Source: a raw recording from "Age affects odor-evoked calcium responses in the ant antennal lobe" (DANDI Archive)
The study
The authors image the antennal lobe of living clonal raider ants (Ooceraea biroi) about two weeks old (nurse-like) or two months old (forager-like), and ask whether odour coding differs between these ages. Ants received five general odorants or two alarm pheromones at 3% or 48% in paraffin oil; the archive also holds solvent controls.

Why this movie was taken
It is one of many recordings in that collection, not chosen for what it shows. A 60-day-old line B worker (ie1-DsRed, ObirOrco-QF2, 15xQUAS-GCaMP6s) receives 48% propionic acid, triggered from 2.4 to 7.4 s (raw metadata: 3 s). GCaMP6s reports calcium in Orco-positive olfactory sensory axons in the glomeruli. Right lobe, two-photon; up is lateral, right anterior, though the picture may be rotated or mirrored. Top: mean of 4 planes 25-70 µm deep; bottom: 85-130 µm; glomeruli elsewhere are missed. Left: fluorescence; right: dF/F against the first 3 volumes (dark grey none, brighter a rise, black a fall). 40 volumes, 1.21 s apart, 0-47.18 s; 0.385 µm per pixel. Planes are aligned in x and y only; depth motion can cause flicker or mottling, and bleaching slow dimming.

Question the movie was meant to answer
Does fluorescence in this older ant's lobe change around the odour stimulus, and if so where, when and for how long, as distinct from motion or bleaching?

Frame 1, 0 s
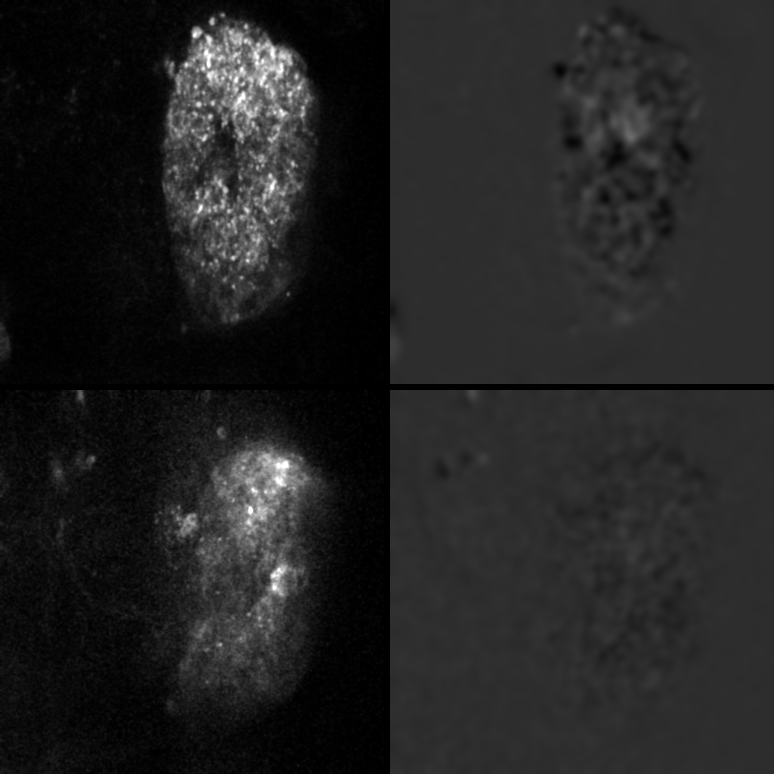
Olfactory sensory neurons in the ant's antenna send their axons into this antennal lobe, where, in insects generally, neurons sharing a receptor converge on the same glomerulus and pass their signal to projection neurons and local interneurons. Odour binding opens receptor-Orco channels, the neurons fire, and calcium enters their terminals, which GCaMP6s reports. Only the Orco-positive sensory input is labelled, so the lobe's output and inhibitory neurons are invisible. Clonal raider ants have about 500 glomeruli, so the packed neuropil here probably contains many small ones. The experiment asks which of them propionic acid, a pungent short-chain acid, recruits in a forager-aged worker.

The lobe is now at rest, before the odour. Sensory terminals fill the superficial planes with dense bright puncta around a darker core that presumably holds fewer labelled axons. The deeper planes are dimmer, partly through light scattering, with a few brighter terminal clusters and a small separate group beside the main lobe. Resting brightness mixes sensor amount with basal calcium, so it does not rank activity. The superficial dF/F mottling pairs small rises and falls, as slight tissue motion or noise would; because this volume belongs to the baseline, it sets the level a real response must exceed. The deep map is nearly flat.

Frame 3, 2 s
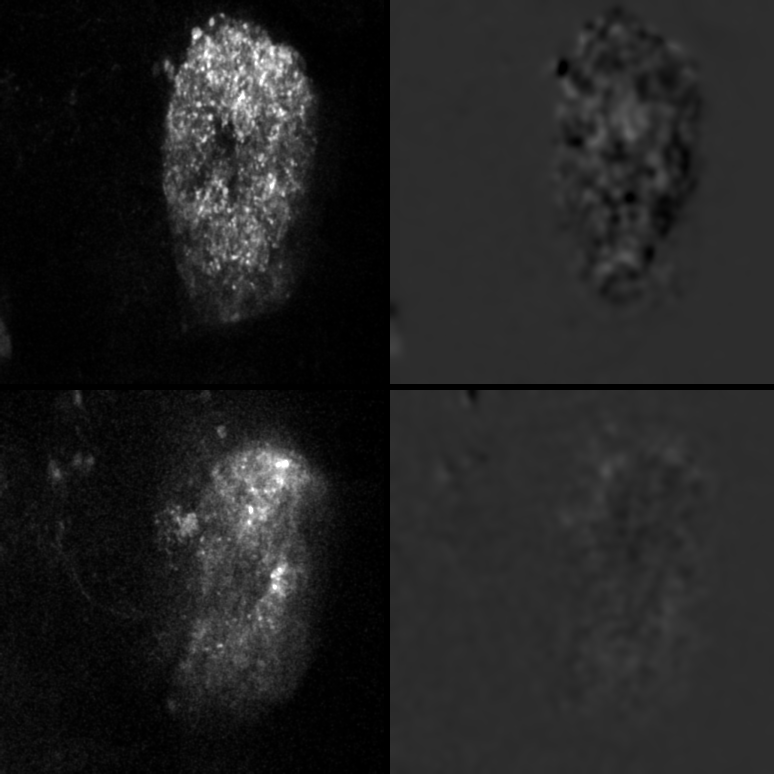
The sensory terminals still show no odour response, as expected: this volume falls at about the moment the valve is triggered, and vapour must still reach the antenna. What changed is probably the lobe's position. At about 1 s the dark core of the superficial neuropil widened and its dF/F fell sharply while much of the rim rose. By 2 s the core, rim and individual puncta had largely returned to their 0 s pattern. Calcium entry would not be expected to rearrange puncta and then restore them, so a brief shift in depth, perhaps from muscle contraction or haemolymph movement, fits better. The deeper terminals barely changed.

This strengthens the motion reading of the earlier mottling and raises the bar for a response. Because the displaced volume is one third of the baseline, the faint central rise and dark rim now are probably its mirror image, and may persist whenever the lobe sits in this position.

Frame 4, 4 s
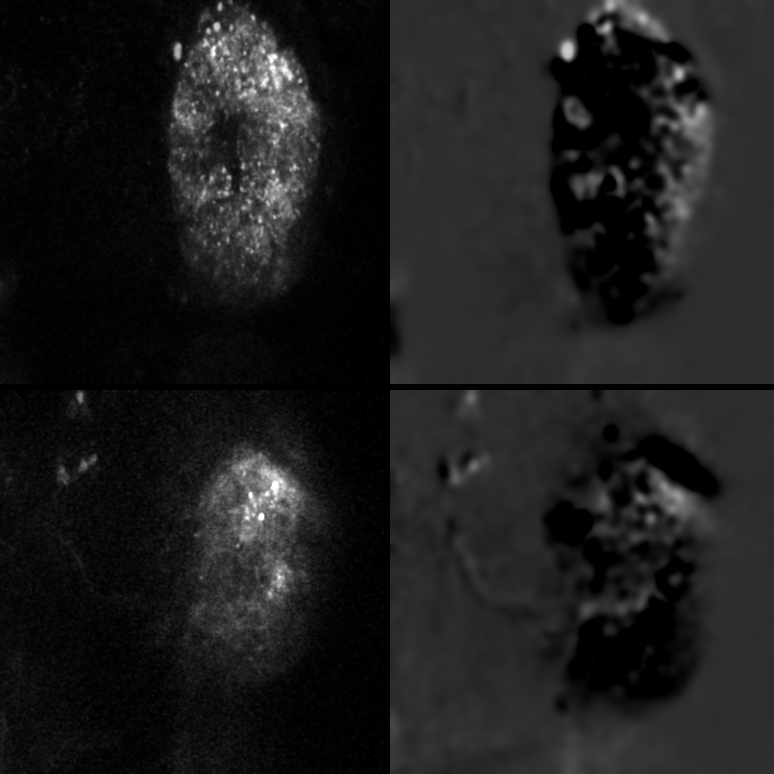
The whole lobe has shifted within about one volume of the valve opening, so any calcium response in the sensory terminals is now mixed with tissue motion. In the superficial planes the dark core lengthens, puncta rearrange, and a broad dF/F fall covers most of the neuropil, while the flank that is nominally anterior rises out to its edge. In the deeper planes the lobe's outline shrinks, and the separate terminal group beside it almost vanishes. Reduced firing would dim these axons but should not remove a cluster and redraw the lobe's border, so a depth shift with some sideways movement fits better. The paired dark and bright edges along the thin fibre beside the lobe support this.

The timing suggests the ant may have reacted to the pungent vapour or the air pulse, but the earlier jolt at 1 s means coincidence is possible. Small rises among the bright deep terminals could include odour-evoked calcium, but only if they hold up once the lobe settles.

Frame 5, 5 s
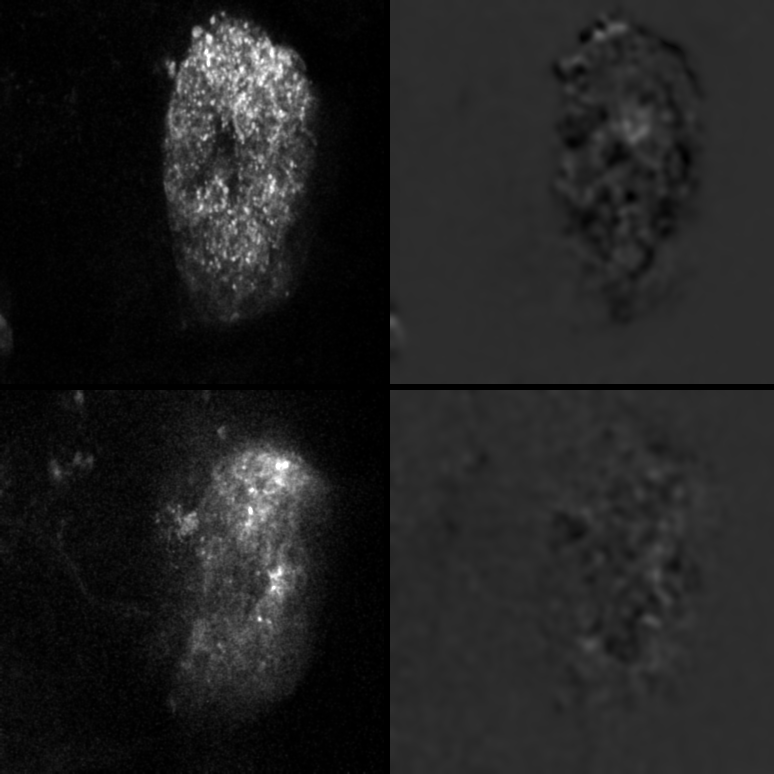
The lobe has sprung back almost to its resting position within one volume, so most of the change at 4 s was movement rather than altered firing. The separate terminal group beside the deep lobe is visible again, the superficial core and puncta resemble their earlier pattern, and the broad dF/F fall and bright anterior flank have collapsed to weak mottling.

The small rises among the bright deep terminals did not hold up: the brightest clusters are back within a few per cent of their starting level. The faint superficial rise beside the core, on its lateral side, is not calcium entry either. It is matched at 0 and 2 s, before any vapour could act, and vanishes when the displaced 1 s volume is left out of the baseline, so it is that jolt's imprint. No response has emerged about 2.4 s after the trigger. That does not yet argue against one, because vapour may still be on its way to the antenna.

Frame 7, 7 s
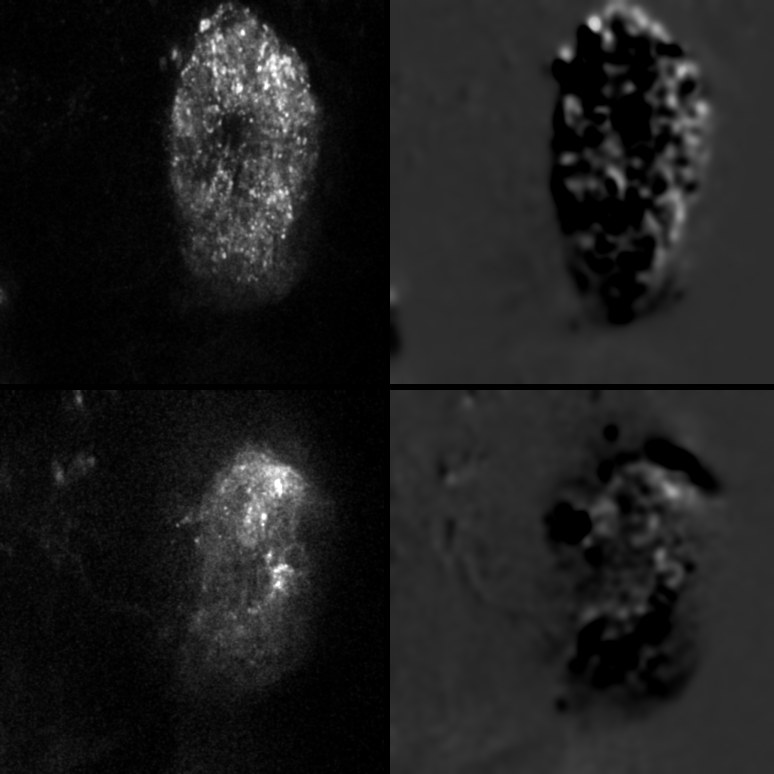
The lobe has jerked out of position again, so the large dF/F changes at 7 s mostly report tissue movement rather than firing of sensory axons. The superficial neuropil shifts laterally and anteriorly and its puncta rearrange, with a broad fall beside a rising anterior flank. In the deeper planes the separate terminal group almost vanishes and the medial half dims, much as at 4 s. The mid-lobe terminals on the deep anterior side behave differently: they fell with the rest at 4 s but now stay at or slightly above baseline while their neighbours dim. That could be the first calcium entry, though motion prevents a firm call.

The quieter volume at 6 s shows no clear response, with those terminals only 2-4% up and the superficial patch beside the core still just the baseline's imprint. It may simply be too early.

The jolts' cause is unsettled. The small superficial shift at 1 s preceded the valve, yet in this ant's other propionic acid trial the only lobe-wide jolt also comes at 4 s, and its oil trial has none. A startle or grooming-like reaction to the acid is therefore plausible.

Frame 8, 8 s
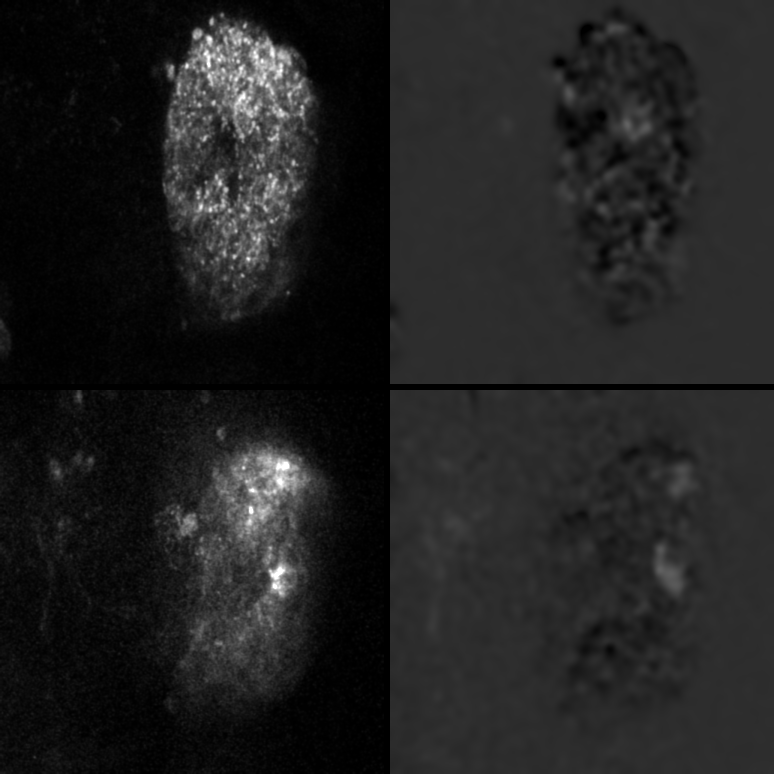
The lobe has returned close to its resting position, and two compact groups of deep sensory terminals now stand out as an odour response. Both lie on the nominally anterior side: the mid-lobe group jumps to about 20% above baseline, from 2-4% in the last still volume at 6 s, and the lateral one rises about 10%. Both overlie bright terminal clusters and lack the paired dark edge that a simple sideways shift would leave, while most other deep terminals stay flat or dim slightly. This fits calcium entering the axons of one or a few glomeruli.

Specificity is supported by this ant's other recordings: a second propionic acid trial raises the same two groups from about 7 s, without a jolt at that moment, and the oil trial shows no such step. The onset is thus probably 4-5 s after the trigger, partly hidden here by the 7 s jolt and delayed by vapour delivery.

Dim, faintly labelled tissue posterior to the lobe also brightens. Its cells are unidentified. The superficial patch beside the core is still only the baseline's imprint.

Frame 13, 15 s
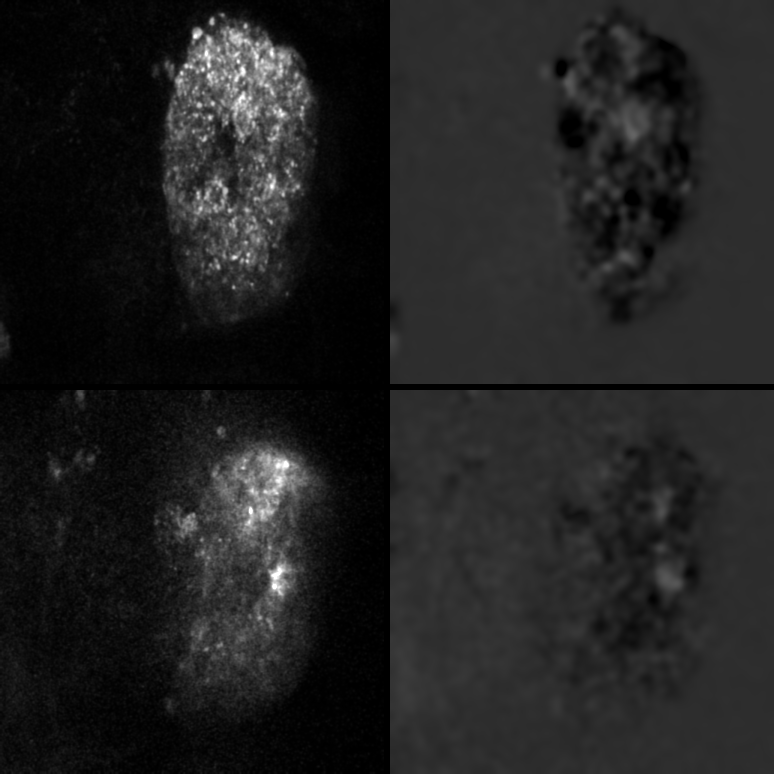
One group of deep sensory terminals, midway along the nominally anterior side, holds a plateau of about 20% from 8 to 13 s without another large jolt, then eases to about 15% by 15 s. Its location stays nearly constant while the lobe's outline and the separate terminal group stay put, as expected of odour-evoked calcium in one or a few glomeruli. The plateau outlasts GCaMP6s decay after the nominal valve closing, so lingering vapour or continued firing is probably involved. In flies, intense odour keeps sensory neurons firing after the pulse, although presynaptic inhibition sharpens the signal at their terminals (PMC4994068).

The lateral rise is briefer and fades by about 11 s, while a fainter one appears further inward, nearer the mid-lobe group. A dark spot develops beside the mid-lobe rise, so slow drift contributes too. The dim tissue posterior to the lobe stays about 20-30% brighter from about 10 s and is now fading; a similar rise occurs in this ant's second acid trial but not with oil.

The superficial neuropil darkens in patches, by about 15% in its lateral-anterior part. Drift could do this; bleaching alone should not be so uneven.

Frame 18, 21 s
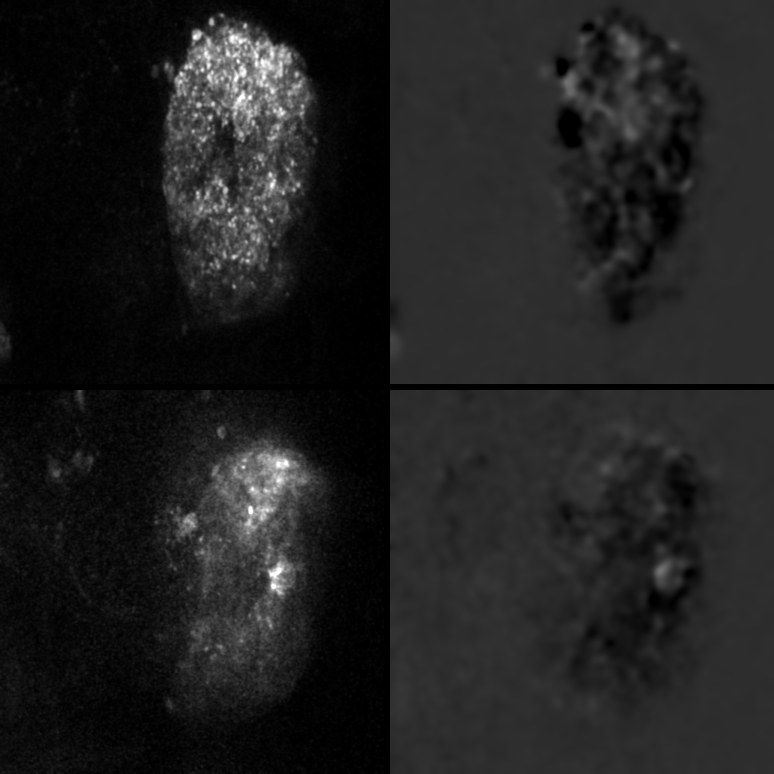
The lobe slips slightly and partly recovers, and the mid-lobe terminals' signal is disturbed with it. From 17 to 19 s the medial part of the superficial neuropil darkens, while at 18 s the deep lobe gains a bright lateral-posterior edge opposite darker tissue. Both patterns subside by 21 s. Bleaching would not reverse, so movement explains most of this dip, which is smaller and slower than the earlier jolts.

The mid-lobe rise breaks up during the slip, then partly returns by 21 s, though its bright centre is weaker than at 15 s. A break and recovery in step with movement says little about calcium. A dark border now hugs its anterior and medial sides, so displacement distorts the late signal, and I would lean on the earlier plateau, taken while the lobe was still, rather than on this part.

The dim tissue posterior to the lobe has returned to baseline, a full rise and fall lasting about 10 s. The fainter rise lateral to the mid-lobe group has nearly gone, and the superficial lateral-anterior terminals have recovered from their dip.

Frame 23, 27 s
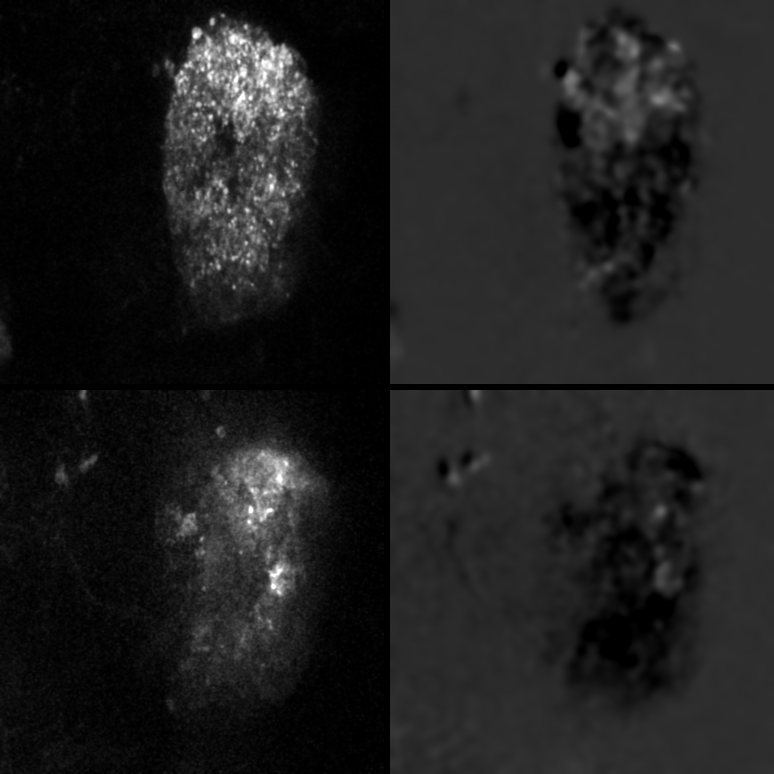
The mid-lobe deep terminals stay modestly raised from 21 to 24 s, then fall to about baseline by 27 s, almost 20 s after the nominal valve closing. Part of this decline may be calcium clearing, but the surrounding neuropil dims with the movement at 27 s, so its rate cannot be read. Such a duration is not by itself evidence against odour: in another ant given 3-hexanone, one strongly responding deep glomerulus was still well above baseline at this time. The dark border on the mid-lobe group's anterior and medial sides persists, so displacement also contributes. The smaller rise lateral to it, seen faintly from 13 s, reappears in the same place around 23 s and fades at 27 s.

At 27 s the lobe moves again: much of the deep neuropil darkens, most strongly medially, while small structures outside the lobe gain paired dark and bright edges.

Meanwhile the superficial lateral-anterior terminals climb to about 15% above baseline, before any new large jolt. This ant's other acid trial shows the same slow dip and rise, and its oil trial stays flat. A late calcium change or a stereotyped slow shift of the tissue could each produce it.

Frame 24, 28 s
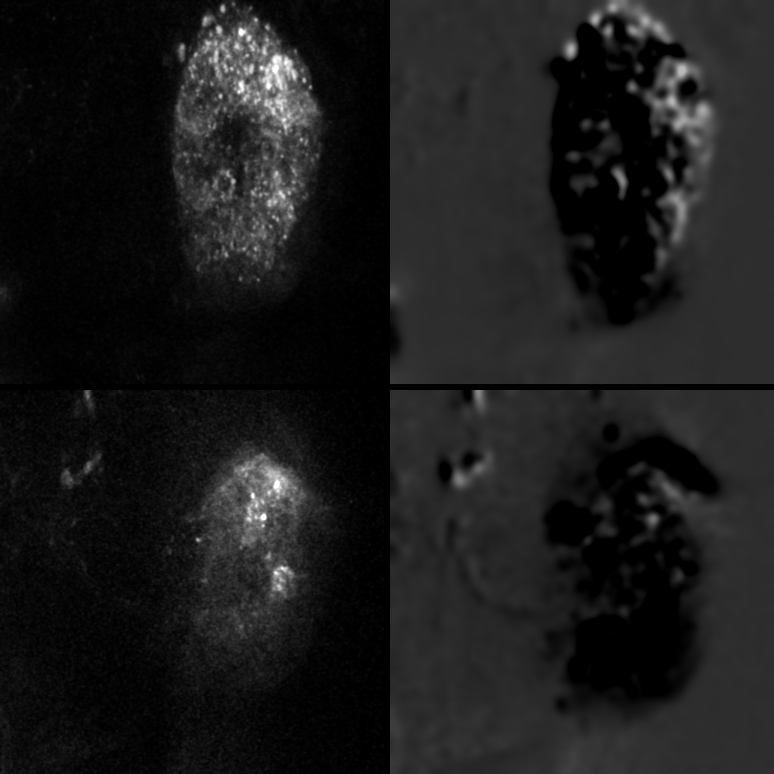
The lobe is jolted again, about as strongly as at 4 and 7 s but some 20 s after the nominal valve closing, so the valve is not needed to trigger every movement. Spontaneous body, gut or haemolymph motion, or continuing agitation after the acid, could be responsible; it does not rule out that the jolt at 4 s was evoked. The broad darkening at 27 s probably marked this jolt's onset.

In the superficial planes the dark core widens, most of the neuropil falls in dF/F and the anterior and lateral margins rise, while a small ring of terminals, perhaps the border of one glomerulus, appears beside the core. The deep lobe's lateral edge pulls inward as the superficial one extends, and the separate terminal group vanishes. A depth shift through a rounded lobe explains these opposite changes better than a sudden, widespread drop in sensory firing.

The mid-lobe cluster is still visible but dimmer, and its dF/F rise has broken up. Because motion dominates, this volume cannot show whether calcium has cleared.

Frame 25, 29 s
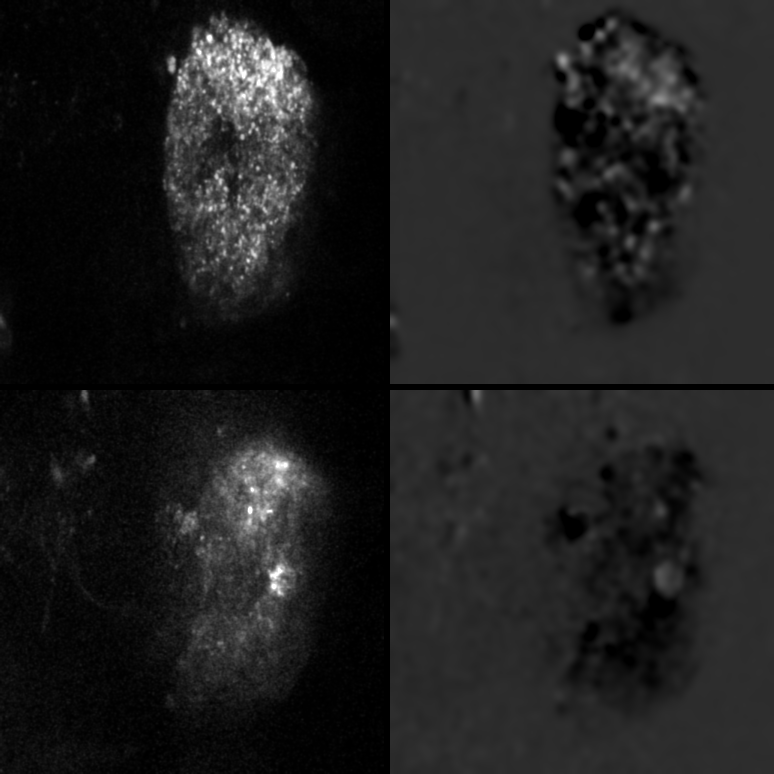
The lobe springs back within one volume, and the mid-lobe sensory terminals regain a small dF/F rise, about 5-7%, as a compact, rounded patch over their bright cluster. The separate terminal group also reappears beside the deep lobe, though part of it stays below baseline, so the recovery is incomplete.

This return cannot separate calcium from position, because a jolt can temporarily hide a sustained calcium signal as easily as it can move a bright cluster. The rounded shape suggests a single glomerulus. With its dark medial border and only a fraction of its 8-13 s plateau left, it is best read as the tail of the response mixed with displacement.

The superficial neuropil keeps a broad lateral rise among mottled losses, continuing the climb that began before this jolt, while the deep medial neuropil remains dim. That deep loss arrived in steps with the movements at 27 and 28 s, so the lobe has probably settled at a slightly different depth or tilt, with bleaching a minor part.

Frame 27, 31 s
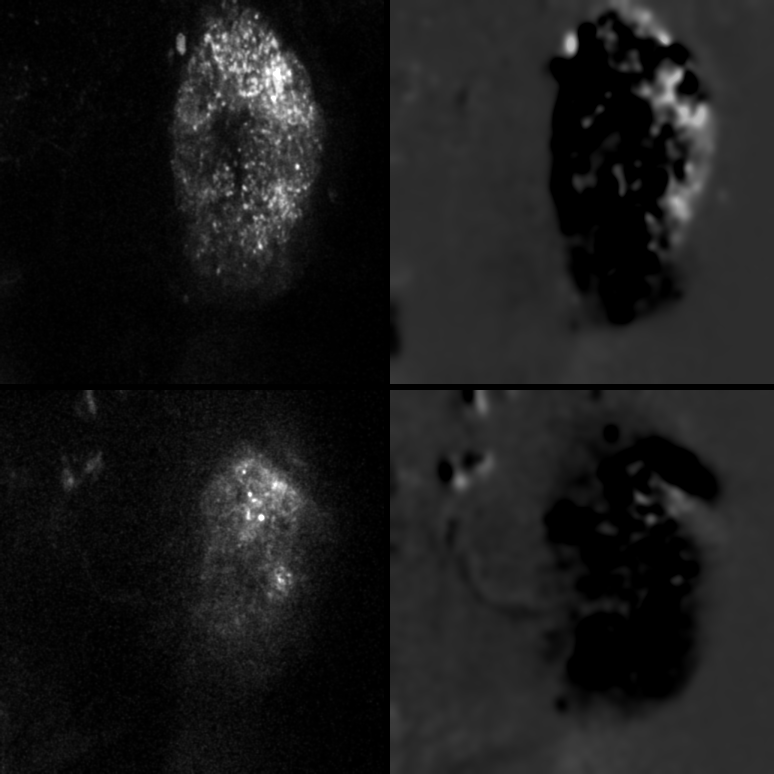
The lobe is thrown out of position again only about 3.6 s after the 28 s jolt, so this near-global loss of signal reports displaced tissue rather than silenced sensory axons. Neuropil and outside structures move together: the small body beside the superficial lobe shifts laterally, and the fine structures beside the deep lobe shift anteriorly. The deep medial neuropil and separate terminal group largely drop out, while the superficial anterior margin rises. The ring of terminals beside the core reappears as at 28 s, suggesting that the lobe repeats much the same excursion.

The jolts at 4 and 7 s were also a few seconds apart, so they may come in bouts, perhaps from gut or muscle contractions. A reaction to the acid could have set off the first bout, since this ant's other acid trial also jolts at 4 s; the present one has no such obvious trigger.

At 30 s, while the lobe was still, the mid-lobe terminals were at most a few per cent above baseline. Their dimming now coincides with motion and cannot be read as calcium clearing.

